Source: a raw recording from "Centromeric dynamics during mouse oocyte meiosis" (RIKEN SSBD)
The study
A collection of confocal time-lapses on SUMO, PIAS ligases, Sgo2 and PP2A at centromeres, and on centromeric cohesion, in mouse oocytes.

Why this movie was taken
It is one of several recordings of oocytes expressing mNeonGreen-PIAS(dn)-Rec8f-CENP-C, a dominant-negative PIAS tethered to kinetochores through what is, by its name, a cleavable Rec8 fragment. A parallel set uses a non-cleavable fragment, Rec8f(nc). Left panel: fluorescence, a maximum projection of 10 planes 2.6 µm apart; green is mNeonGreen on the fusion, magenta is H2B-mCherry (chromosomes). Right panel: transmitted light, middle plane only. 147 frames, about 6.02 min apart, 0 to 879 min; 0.119 µm per pixel, 30 µm field. The stage at the first frame and any treatment times are not recorded. Jumps of the whole field are probably the microscope re-centring. Images are smoothed, gamma 0.8, with one fixed contrast per channel, so a weak channel can show mostly background; bleaching is uncorrected. One frame is missing and black. Projection hides depth. The recording was not chosen for what it shows and may be uneventful.

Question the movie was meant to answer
How do the tethered fusion's signal and the chromosomes behave over time in this oocyte?

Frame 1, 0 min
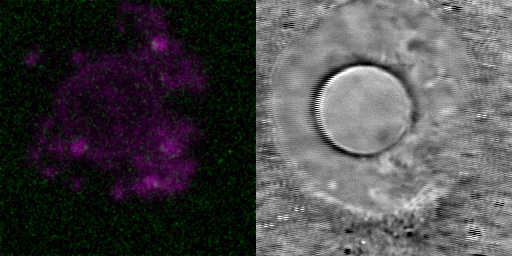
This mouse oocyte is still in prophase I, with an intact germinal vesicle about 23 µm wide and a smooth, round nucleolus of about 11 µm. H2B-mCherry shows its chromatin as diffuse patches, a faint shell around the nucleolus and a few brighter clumps, probably chromocentres of clustered pericentromeric heterochromatin. Individual bivalents are not yet condensed. mNeonGreen barely rises above background, but faint signal coincides with several bright clumps, where a CENP-C fusion should sit; much of the rest is noise.

In other work, high cAMP holds CDK1 inactive during this arrest. Once CDK1 activates, the nuclear envelope breaks down, chromosomes condense and bivalents align on a spindle. APC/C then releases separase, which cleaves Rec8 cohesin along the arms, while Sgo2–PP2A keeps centromeric Rec8 uncut so that sister chromatids stay together until meiosis II.

The fusion holds a dominant-negative PIAS, expected to interfere with SUMO ligation, at kinetochores through a Rec8 fragment. If separase cuts that fragment, the mNeonGreen–PIAS part should leave CENP-C, making its loss a possible readout of local cleavage near anaphase I. The design is probably meant to confine interference largely to meiosis I, with the non-cleavable version retaining it. Whether this oocyte resumes meiosis is not yet known.

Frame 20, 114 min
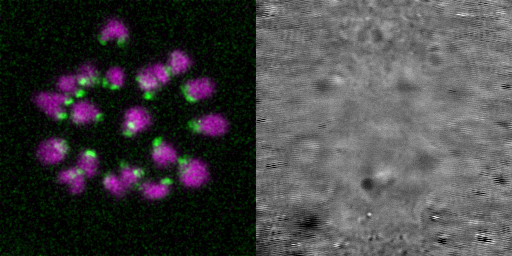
The oocyte has resumed meiosis and reached early prometaphase I. Its nucleus and 10 µm nucleolus are still intact at 18 min, but by 30 min only a small nucleolar remnant is left and the chromatin has drawn together, so nuclear envelope breakdown falls between those times, presumably driven by CDK1. A thin, folded outline lingers around the chromosome region until about 90 min, probably envelope or ER remnants. The chromatin condensed into a tangled mass, then resolved into compact bodies, probably bivalents, by 60 min.

The mNeonGreen fusion appeared at centromeres by 30 min and built up until about 60 min. Breakdown probably let a cytoplasmic pool reach CENP-C sites; centromere compaction or continued translation could contribute. Its summed signal over the chromosomes peaks between 54 and 90 min and is about a quarter lower by 114 min, with all foci still present. Separase should be inactive this early, so bleaching or turnover is the likelier cause.

From 60 to 114 min the chromosomes spread from roughly 17 to 22 µm across, with most centromeres now facing inward and arms outward. In other mouse oocytes, a growing central microtubule mass pushes chromosomes outward this way. Microtubules are unlabelled here, so that is inferred.

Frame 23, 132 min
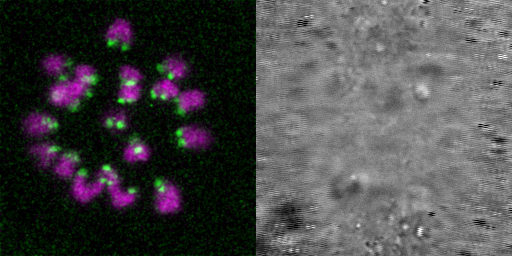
The oocyte is still in prometaphase I, with its bivalents held in a broad shell about 22 µm across and no metaphase plate. Spreading has nearly levelled off, while individual bivalents keep shifting and turning within the shell.

Homologous centromeres are now easier to tell apart. The outlying bivalent keeps an arched shape with fusion foci at both feet facing the interior, and another at the shell's edge now presents two foci side by side, about 1 µm apart. Mouse chromosomes are telocentric, so this fits homologues joined through their arms with both centromeres toward the probable central microtubule mass. Most bivalents lack the stretched, opposed centromeres expected of stable bi-orientation. Their restlessness probably reflects lateral or short-lived microtubule contacts, as seen in other mouse oocytes.

The fusion remains at centromeres without a sustained decline. Brief dimming of central foci, and the weak H2B around one pair, probably reflect depth or rotation between widely spaced planes rather than cleavage.

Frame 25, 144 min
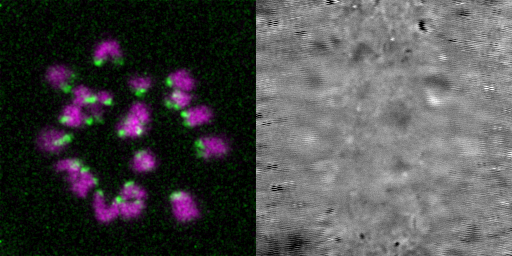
The oocyte remains in prometaphase I: its bivalents keep turning within a shell still about 22 µm wide, with no metaphase plate. Centromere spacing fluctuates rather than opening steadily. The outlying arch's feet had been 2.0–2.3 µm apart at 108–120 min, had closed to about 1.7 µm by 132 min, and are about 2.7 µm apart at 144 min, while the bivalent slides a few micrometres along the shell's edge. The central pair, faint in H2B at 132 min, appeared at 138 min as two chromatin lobes, each carrying a focus, which supports depth or rotation as the cause of the earlier weak signal. It then overlapped a neighbouring bivalent, so those two can no longer be told apart.

A closing and reopening of this kind fits short-lived microtubule pulls, or simply rotation into and out of the image plane; the arch has not stretched straight as a bi-oriented bivalent would.

The fusion persists at centromeres. Softer foci on a few bivalents match their turning, so the frames give no sign of separase cleavage.

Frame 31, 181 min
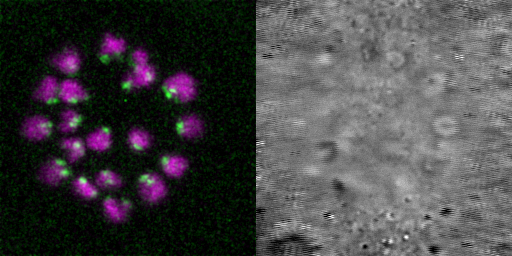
The oocyte is still in prometaphase I. Its chromosome shell stays about 22 µm across but fills in more evenly as bivalents disperse around it, with no plate forming. The overlapping central bivalents come apart by 169 min, and about 19 bodies can now be distinguished, close to the 20 bivalents expected in mouse. Probably microtubule forces continue to spread and turn them, while arm cohesion keeps homologues joined.

Centromere separation does not progress. The outlying arch's feet draw back to about 1.5 µm apart by 163 min, reopen to about 2.2 µm at 175 min, and are less distinct by 181 min, so its spacing goes on fluctuating. A central bivalent shows foci on opposite sides at 151–157 min, roughly 1.6 µm apart, but loses that arrangement by 163 min, so this was either a brief attachment or rotation.

The fusion remains on centromeres, mostly facing inward, with a summed signal roughly an eighth lower than at 144 min. Some foci look softer, unevenly and while bivalents turn, and homologues stay joined, so separase cleavage is not indicated.

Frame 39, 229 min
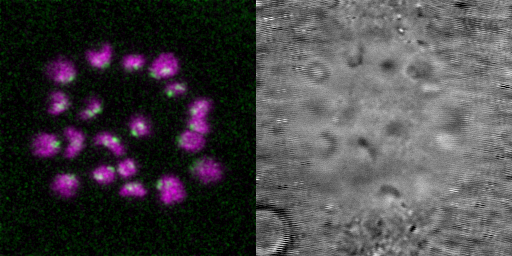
The oocyte is still in prometaphase I, about three hours after its nuclear envelope broke down, and no metaphase plate has formed. Its bivalents keep sliding and turning around a hollow region, probably occupied by microtubules. The shell fluctuates around 20–22 µm without lasting expansion. About 20 bodies can now be distinguished, matching the expected bivalents and suggesting that homologues remain joined by arm cohesion.

Their attachments still look unsettled. A bivalent near the centre appears as a bent pair of arms with fusion signal at the bend by 205–211 min; at 229 min two foci are resolved about 1.5 µm apart. Rotation could reveal them as readily as pulling. Neighbours at the shell's edge also come together and part.

From about 199 min, many fusion foci look softer and lie over chromatin rather than at its inner edge. This fits turning centromeres, perhaps with bleaching; with no homologue separation, separase cleavage is not indicated.

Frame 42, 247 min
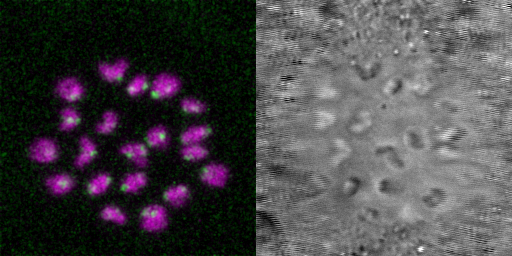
The oocyte remains in prometaphase I, but a few bivalents now show a more sustained pairing of opposed centromeres. In one below the centre, fusion foci lie toward opposite ends and move from about 1.6 to 2.5 µm apart by 241–247 min, keeping much the same axis. A smaller bivalent near the shell's edge also carries foci at opposite ends from 235 min. This may be early bi-orientation, with microtubules pulling homologous centromeres against arm cohesion, though tilting could contribute.

Most bivalents are less settled. The bent central one turns so that its focus shifts from one flank to the other by 241 min, and the trio at the shell's edge loses one member. Twenty bodies remain, without a plate, in a smooth, granule-poor zone consistent with a microtubule mass excluding organelles.

Individual foci soften and sharpen again as bivalents turn. Beneath that, the fusion's summed signal has fallen to less than half its 90 min level, gradually and on joined homologues, while H2B has stayed level. This fits mNeonGreen bleaching or slow turnover of the fusion; separase cleavage is not indicated.

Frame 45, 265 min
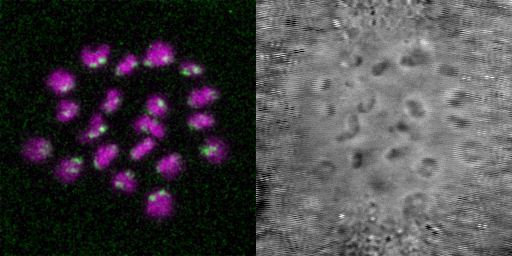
Prometaphase I continues in this oocyte, with all 20 bivalents still distinct in a dispersed shell about 24 by 21 µm and no plate. Evidence for early bi-orientation remains mixed. The bivalent below the centre keeps its long axis but becomes about a third narrower, forming a slender rod by 265 min. This could reflect tension between homologous centromeres, but its fusion foci soften and its length barely changes, so rotation onto a narrower side is equally plausible. The small bivalent near the shell's edge brings its foci together at about 1.3 µm, then shows them nearer opposite ends, about 2 µm apart, so its attachments have probably not settled.

Elsewhere bivalents are still turning: a chevron-shaped one loses its clear focus at 259 min and then shows two near its bend, about 1.5 µm apart. Bright foci return on this and several edge bivalents, so these brief fadings come from turning or depth, and the summed fusion signal holds level over this interval. Separase cleavage is still not indicated.

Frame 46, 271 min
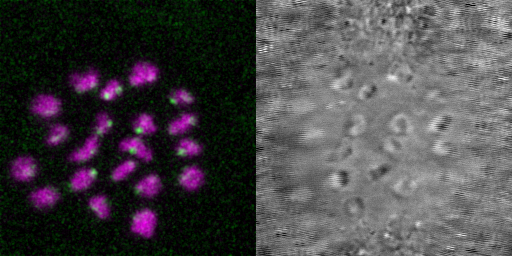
This oocyte is still in prometaphase I: its 20 bivalents stay joined and dispersed, with no plate, and shift by about 1 µm or less relative to one another once the re-centring of the field is discounted. Several keep reorienting. The chevron-shaped bivalent straightens into a rod about 4 µm long and loses its pair of bright foci, while its upper neighbour now shows two, about 1.6 µm apart. One near the centre turns its bright focus to the opposite flank, probably through lateral or short-lived microtubule contacts.

A few hold their axes. The slender rod keeps its direction and length without clear stretching, and the bivalent beside it carries fusion signal at opposite ends, roughly 3 µm apart, a plausible early bi-orientation.

Fusion foci fade on several edge bivalents but sharpen on central ones. Transmitted-light contrast of the chromosomes also changes, so a focus shift, with turning, explains this better than separase cleavage.

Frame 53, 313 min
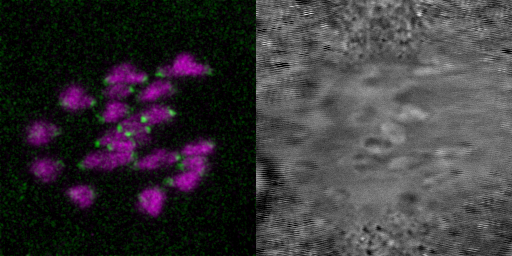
The oocyte is moving from unsettled prometaphase into widespread bi-orientation, probably as its microtubule mass becomes a bipolar spindle. Many bivalents stop turning independently and lie nearly parallel, with fusion foci at opposite tips, a change clearest between 289 and 301 min. That is about 4.5 h after envelope breakdown, within the range of control mouse oocytes, whose spindles become bipolar at 3.4 ± 1.3 h (PMC7253481). One bivalent at the shell's edge shows the pull well: its centromeres move from about 3.5 µm apart at 283 min to about 6 µm by 313 min, while its arms bulge outward between them. Rotation alone would hardly align so many bivalents at once. The granule-poor zone also develops fine streaks along roughly this axis, consistent with spindle fibres.

Several bivalents gather centrally, so individual counting is no longer reliable. Others lag, including a few at one side whose visible foci face the group, and no plate has formed.

Homologues remain joined, so arm cohesion presumably resists the pull. The fusion sits as sharp foci at centromere tips, yet its summed signal is now about a quarter of its 90 min level. This loss precedes any homologue separation, so bleaching or turnover explains it better than separase cleavage.

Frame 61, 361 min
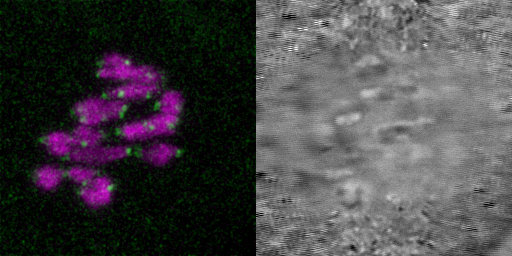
The bivalents are now congressing: the oocyte is gathering them toward the spindle's middle, though only into a loose, slanted band so far. Along the probable spindle axis, the group stays about 22 µm long until 343 min, then shortens to roughly 17 µm by 361 min, while hardly changing across it. Individual bivalents keep their long parallel shapes, so inward movement explains this better than the spindle tilting out of view.

Stragglers account for much of the gain. A pair lying beyond the main group at 343 min has probably joined its flank by 361 min. A neighbouring rounded bivalent shows one clear focus facing the group at 343 min and foci on opposite sides by 355–361 min, suggesting late bi-orientation. Bivalents at the other side still trail.

Several bivalents remain stretched, one with foci about 6 µm apart at 331 min, so arm cohesion presumably still holds against the pull. The fusion persists at many centromeres; separase cleavage is not indicated.

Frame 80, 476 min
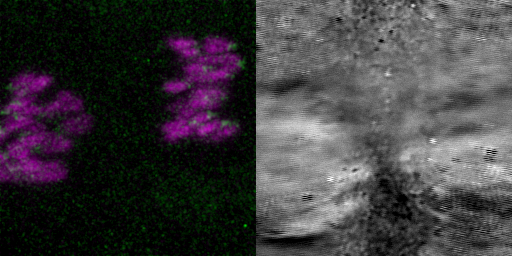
The oocyte has entered anaphase I. The chromosomes still form one slightly widened mass at 470 min, and by 476 min the homologues lie in two masses with centres about 20 µm apart, along the axis on which the bivalents had been stretched. Separase has presumably cut arm cohesin, freeing the spindle to pull homologues apart. No chromatin bridges the gap of about 8 µm, though one mass is partly out of view, so equal segregation cannot be checked.

Congression before this was unsteady: the group spanned about 16–23 µm along the axis as stragglers came and went, then about 13 µm at 458 min, still a slanted band rather than a tight plate.

Fusion foci, sharp at 458 min, look dimmer and blurred at 476 min, with signal toward the poleward sides of both masses. Summed over the chromosomes, however, the fusion signal does not fall as homologues separate. The softening is therefore probably motion blur during a fast movement, and no burst of separase cleavage is evident at the tethers. The larger loss, to about a fifth of the 90 min level, happened gradually before anaphase.

Granular cytoplasm now pushes between the masses from one side, possibly early furrowing.

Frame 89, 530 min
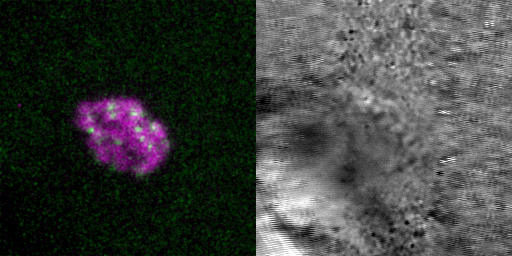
The oocyte has completed homologue separation and is probably passing through telophase I. One set of chromosomes is followed here, most likely the one fully in view at 476 min. Its partner has left the field, and cytokinesis is not seen; broad granular cytoplasm around the followed set suggests that it stays in the oocyte.

Separate chromosome rods pack into a dense mass by 494 min, then a curved band about 4 µm thick at 506–512 min. Fusion foci favour its convex side, as expected if centromeres led toward the pole and arms trailed. By 530 min the band has become an oval about 11 by 9 µm, with foci spread across it, so it has probably tilted face-on rather than decondensed.

Foci are sharper again at 482 min, and this set then carries about two thirds of both the fusion and the H2B signal that the whole group had at 458 min. Fusion per unit of chromatin is thus unchanged across anaphase I, which gives no support to cleavage of the tethers. As the chromosomes pack, the summed fusion signal roughly doubles by 530 min while H2B rises by only about a third. A similar rise occurs in compact chromosomes of an oocyte carrying the non-cleavable fusion, so it is probably reloading between divisions or better capture of a compact mass by the widely spaced planes.

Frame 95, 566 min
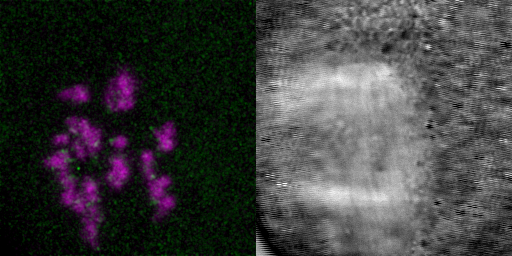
The chromosome set has loosened and scattered, probably entering prometaphase II as new microtubules assemble among the chromosomes. The compact oval opens into a ring at 536–542 min, with fusion foci partly lining its hollow centre. It breaks up at 548–554 min and is spread over about 15 by 21 µm by 566 min. The chromatin stays condensed, so no interphase nucleus has re-formed. A smooth, granule-poor zone with faint streaks grows around the chromosomes, consistent with a spindle and favouring this being the oocyte's own set.

Some dispersal is plausible during spindle reassembly, but scatter this wide could also mean that sister chromatids have lost centromeric cohesion. Bodies overlap too much to distinguish 20 sister pairs from about 40 chromatids.

Fusion foci are sharp at 542 min, weaken from 548 min and are mostly faint by 566 min. Their summed signal falls to about a third of its 536 min level while H2B drops by less than a fifth. Separase cleavage is an unlikely cause: the fall comes over an hour after homologue separation, and compact chromosomes carrying the non-cleavable fusion also lose the signal as they disperse. Release of recently loaded fusion, or poorer sampling of scattered chromosomes between planes, fits better.

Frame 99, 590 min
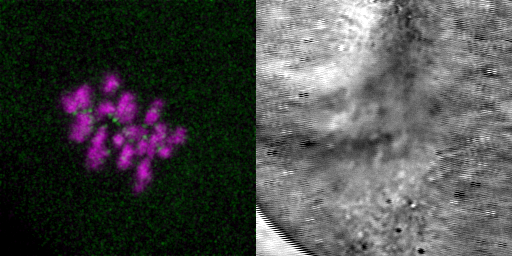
The oocyte is drawing its scattered chromosomes back together, which fits early congression in meiosis II. Outlying groups move in stepwise: those on one side close in by 578 min, the last isolated body joins by 584 min, and one on the opposite side still protrudes at 590 min. The spread falls from about 21 to 14 µm along its former long dimension, leaving a loose, slanted group, not a plate. This recovery favours spindle reassembly over complete loss of sister cohesion as the cause of the earlier scatter, though overlapping bodies still prevent a count of sister pairs versus chromatids. The smooth, streaked zone becomes smaller and less distinct, so a tilting spindle may contribute to the apparent shortening.

Fusion foci are more distinct again at 572–578 min and remain at 590 min, several on chromosome edges facing the group's interior. The recovery is partial: the summed signal returns to less than half its level in the compact mass at 536 min, close to what this set carried just after homologues parted. The bright compact stage was therefore a passing rise, and retained or newly loaded fusion could supply the signal that remains.

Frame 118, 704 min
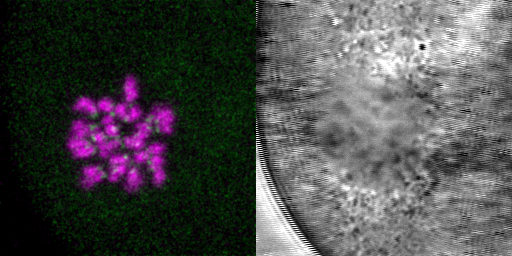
The oocyte is holding its chromosomes in a meiosis II array and shows no second anaphase. The slanted group opens into a broad rosette between 608 and 650 min, then stays about 12–15 µm across while individual bodies shift. Many edge chromosomes point their arms outward, including one that protrudes from about 632 min, and fusion foci lie mainly at inward-facing ends. This could be a metaphase II plate seen nearly end-on, or a shell still in prometaphase II; the projection cannot separate them. The smooth, granule-poor zone becomes broader and rounder around the chromosomes, so the spindle has probably turned relative to the view. Mouse oocytes normally arrest at metaphase II.

About 18–20 bodies can be told apart at 650–668 min, which fits sister pairs better than about 40 separate chromatids. This weakens my earlier concern about widespread cohesion loss, although overlap could hide some single chromatids.

The fusion persists at centromeres well over three hours after homologue separation, without progressive loss. Incomplete cleavage or reloading of new protein remain possible.

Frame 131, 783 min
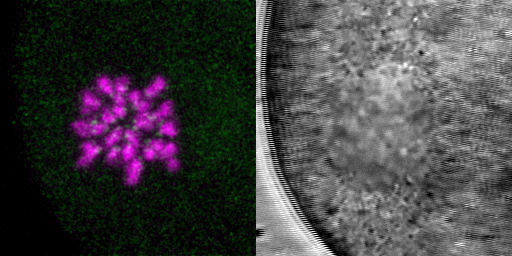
The oocyte is still holding its meiosis II array, with no sign of sister separation about five hours after homologues parted. The rosette stays about 13–14 µm across, and its chromosomes jostle rather than disperse. One with outward-pointing arms, projecting beyond the edge until about 747 min, appears to have been drawn to the margin by 759 min, while another projects from the opposite side at 771–783 min. This radial arrangement inside a persistent rounded, smooth zone favours a metaphase II plate seen nearly end-on, though depth is still hidden. In other mouse oocytes, Emi2 maintains this arrest by inhibiting APC/C, which keeps separase in check.

At 728 min about 20–22 bodies can be distinguished, again closer to sister pairs than to 40 single chromatids, so centromeric cohesion probably largely survives. A small body at the edge could be a chromatid or a tilted pair.

Fusion foci are clear at inner chromosome ends at 728 min but weaker by 783 min. Earlier fading reversed, so tilt, depth or bleaching could explain this as readily as real loss.

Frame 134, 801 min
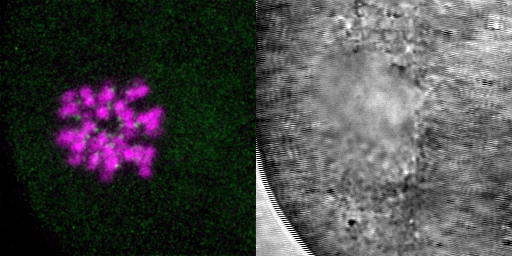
The oocyte is still holding its meiosis II array, and sister chromatids show no coordinated separation. The chromosome that projected beyond the rosette at 783 min draws in by roughly 1 µm and lies against its neighbours by 795–801 min, so the array becomes slightly more compact at about 12–13 µm. Kinetochore microtubules probably pulled it toward the plate, though tilting could shorten its projection too. The small body at the opposite corner of that side stays at the margin, still unresolved as a chromatid or a tilted pair. The array and the cell edge shift together, so this is re-centring rather than spindle migration.

Fusion foci become clearer from 789 min, and by 801 min several line a small central gap, with chromosome arms pointing outward. This shows the weakening noted at 783 min was not lasting loss: depth or tilt explains it better than bleaching or cleavage, and the fusion remains on meiosis II centromeres.

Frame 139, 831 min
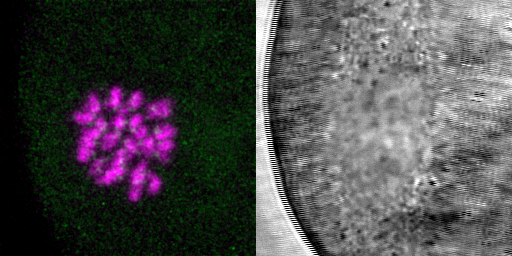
The oocyte still holds its meiosis II array, and no sister separation has begun. The rosette stays about 12–14 µm across, but its chromosomes rearrange: the small central gap that fusion foci lined at 801–807 min is less distinct from 813 min, as inner bodies become more evenly spaced. This is probably small kinetochore-driven shifts within a plate seen nearly end-on, with some tilting. About 20–22 bodies can be distinguished at 819 min, again fitting mostly intact sister pairs.

The corner cluster opens out from 813 min into an elongated, two-lobed body reaching about 1–2 µm beyond its neighbours and a small rounded one, clearly apart by 831 min. This could be overlapping pairs coming apart or a single chromatid; with one isolated case, it does not indicate anaphase.

Fusion foci persist but move from the central gap toward positions over chromatin and look softer by 831 min. Similar fading has reversed before, so turning or depth remains likelier than cleavage.

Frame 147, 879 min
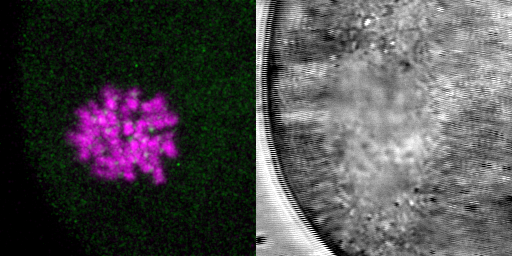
The oocyte ends the recording still holding its meiosis II array, nearly seven hours after homologues parted, and no sister separation is seen. Its chromosomes keep jostling, and the rosette finishes rounder, about 13 by 12 µm. They overlap more at 861 and 879 min but are more distinct at 873 min, which fits tilting or movement in depth. Separation along the line of sight would be hard to exclude, but it should not reverse like this.

The small rounded body in the corner cluster appears as a bent arm at 837 min and an elongated rod by 849–861 min, so the isolated-chromatid reading at 831 min was probably an arm seen end-on. By 879 min most of the cluster is drawn in, leaving one arm projecting, probably through kinetochore-driven movement or tilt.

Fusion foci return among the inner chromosomes at 837 and 855 min, and several remain at the end. No lasting loss is therefore evident after anaphase I, leaving incomplete cleavage or reloading with new fusion as possible explanations.

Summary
A mouse oocyte divides homologues in meiosis I but keeps sister chromatids joined until meiosis II, which requires arm cohesin to be cut while centromeric cohesin is protected. Here the germinal vesicle broke down at 18–30 min and bivalents condensed by 60 min. They spread into a shell about 22 µm wide and turned restlessly for hours, probably through unstable microtubule contacts. Widespread bi-orientation appeared at 289–301 min, about 4.5 h after breakdown and within the range for control oocytes (3.4 ± 1.3 h to bipolarity, PMC7253481). Congression followed but formed only a loose band. Homologues separated between 470 and 476 min, presumably after separase activation. The set followed packed tightly, scattered by 566 min without decondensing, and regathered by 590 min. From about 650 min it formed a rosette 12–15 µm wide, probably a metaphase II plate seen nearly end-on, which persisted to 879 min. Counts near 20 favour mostly intact sister pairs. Microtubules, cohesin and enzyme activities were inferred, not imaged.

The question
The movie answers this partly. Chromosome behaviour is clear through anaphase I, but overlap limits what can be said about meiosis II. The fusion loaded onto centromeres after nuclear envelope breakdown, peaked at 54–90 min, then declined steadily to about a fifth of that by 458 min, before homologues parted. Oocytes with the non-cleavable fusion decline similarly, so bleaching or turnover is likelier than separase. Across anaphase I itself the summed signal did not drop; foci only looked blurred at 476 min. It rose in the compact chromosomes, fell as they scattered, as it also does with the non-cleavable fusion, and then stayed low but nearly constant to 879 min. No step of loss marking linker cleavage is therefore seen. Partial cleavage masked by reloading remains possible, since projection, bleaching and display scaling make these readings approximate.

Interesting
1. *Meiosis II arrays differ between the two fusions.* Over the last 2.7 h this oocyte has no chromatin bodies detached from its array, and two other oocytes with the cleavable fusion have almost none. Three with the non-cleavable version average about two to five. Lasting tethering of dominant-negative PIAS might weaken sister cohesion or alignment, yet residual centromere signal does not clearly separate the constructs. I am confident of the difference in these six movies, unsure of its cause; some bodies could belong to a polar body. Chromosome spreads and more oocytes, with a PIAS-inactive fusion, would test it.

2. *Anaphase I without a tight plate, then wide scatter.* Chromosomes still spanned about 13 µm along the stretch axis at 458 min. After anaphase the set spread over about 15 by 21 µm and regathered. Similar scatter appears in another cleavable oocyte and a non-cleavable one, whereas control oocytes reform a bipolar spindle within about 0.1 h of entering meiosis II (PMC7253481). PIAS interference might impair alignment or spindle reassembly, but every oocyte compared carries PIAS(dn), so normal variation is not excluded. Tubulin imaging with an inactive fusion would help.

3. *Growing diffuse cytoplasmic signal.* The mNeonGreen-channel haze in the cytoplasm roughly doubles by the end, well above the medium. It also grows in oocytes with the non-cleavable fusion, so it cannot be credited to cleaved protein; continued synthesis or release from centromeres are likelier, and autofluorescence may add. Photobleaching, uninjected controls, a second tag on CENP-C and separase inhibition would separate turnover, reloading and cleavage.

